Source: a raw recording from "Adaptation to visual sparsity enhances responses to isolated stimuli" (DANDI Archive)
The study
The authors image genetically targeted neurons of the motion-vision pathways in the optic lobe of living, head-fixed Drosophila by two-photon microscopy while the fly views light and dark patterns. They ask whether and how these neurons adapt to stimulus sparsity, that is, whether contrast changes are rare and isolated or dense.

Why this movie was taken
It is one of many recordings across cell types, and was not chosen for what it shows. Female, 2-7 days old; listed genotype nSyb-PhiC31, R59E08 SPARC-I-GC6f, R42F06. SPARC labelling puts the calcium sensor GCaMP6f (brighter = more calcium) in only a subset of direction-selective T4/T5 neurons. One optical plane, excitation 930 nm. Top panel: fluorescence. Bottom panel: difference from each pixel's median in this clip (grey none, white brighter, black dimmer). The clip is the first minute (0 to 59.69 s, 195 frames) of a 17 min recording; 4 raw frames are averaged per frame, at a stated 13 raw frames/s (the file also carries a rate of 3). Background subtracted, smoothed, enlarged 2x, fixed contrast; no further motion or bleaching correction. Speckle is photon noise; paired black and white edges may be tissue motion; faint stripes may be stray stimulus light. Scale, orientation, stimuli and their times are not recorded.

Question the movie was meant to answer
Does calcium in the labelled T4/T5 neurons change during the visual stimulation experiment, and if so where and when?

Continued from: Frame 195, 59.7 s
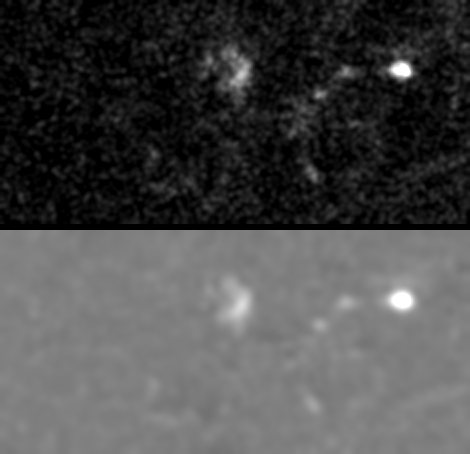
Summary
T4 and T5 neurons compute the direction of light and dark motion and, from other work, send axons to direction-specific layers of the lobula plate. Depolarisation opens calcium channels, and GCaMP6f reports the rise. In this sparsely labelled plane, most arbors are near rest at 0.0 s. One set-apart terminal holds raised calcium from 0.3 to about 7 s. A row of swellings, a limb of the upper arbor and the same terminal then brighten in turn at 8-12 s. From 12.9 s a beaded neurite and a ring-like terminal rise together, with a lower cluster active at 12.6 s and again at 15-16 s; all are quiet by 20.0 s. From 24.3 to 27.1 s a second lower cluster, the ring-like terminal and the outer boutons rise and fall in sequence. The row returns at 32.6 s, followed by a bouton of the ring-like terminal and, at 34.8 s, a triangular group. After a quiet spell, the set-apart terminal is bright from 44.9 to 51.1 s, while the beaded neurite peaks at 46.5 s and an outlying chain at 47.7 s. The row, upper arbor and set-apart terminal are active once more at 57.5-59.7 s. Calcium therefore very probably changes in local, staggered bouts at recurring sites rather than across the whole population.

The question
The movie answers this largely for where and when, and only partly for why. Calcium very probably changes in single terminals and small bouton groups. Most active sites carry faint traces at rest and several respond more than once in place, so exposure of new tissue is an unlikely explanation. The row is active at 8.6, 32.6, 45.8 and 57.8 s, and the beaded neurite brightens with the ring-like terminal at 12.9 s but without it at 46.5 s. Stimuli were not recorded, but photon noise in unlabelled tissue, a likely proxy for stray display light, climbs at about 8-13, 32-37 and from 57 s, and falls at about 22-27 and 46-51 s. The same course appears in another fly given a recording of this kind. Most bouts here begin in or shortly after these changes, and the cells are silent through much of the steady bright and dark periods; the rise at 0.3-7 s is an exception. A visual drive is therefore likely, but with only five such changes the link is not statistically secure, and adaptation to sparsity cannot be tested.

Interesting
1. Response duration varies at one site: the set-apart terminal is raised for about seven, two and over six seconds on different occasions, and the beaded neurite for over three seconds and then about one. Differing input explains this better than a fixed property such as slow calcium clearance. I am fairly sure of the durations, less of the cause. Repeated identical motion stimuli would test it.

2. The row, upper-arbor limb and set-apart terminal become active in the same order at 8-12 and 57-60 s, about 49 s apart, each time as stray light seems to rise. A repeated moving light edge crossing the same receptive fields could do this, and responses during falling light would then suggest T5. My confidence in the order is moderate, with two repeats only. The full recording with its stimulus log would settle it.

3. Brain movement is small in most bouts and no larger than in the quiet seconds after 17 s; only around 33.2-34.2 s does the plane clearly shift, by about a third of a terminal's width. A biological link between movement and activity is therefore not supported here. A calcium-insensitive marker would test it directly.

4. The ring-like terminal keeps a dim centre at 14.8 and 26.2 s. It may be a looped neurite, a terminal containing a sensor-excluding organelle, or less likely a cell body. The recurring shape is fairly secure, its identity is not. A high-resolution stack with membrane, mitochondrial and nuclear markers would identify it.

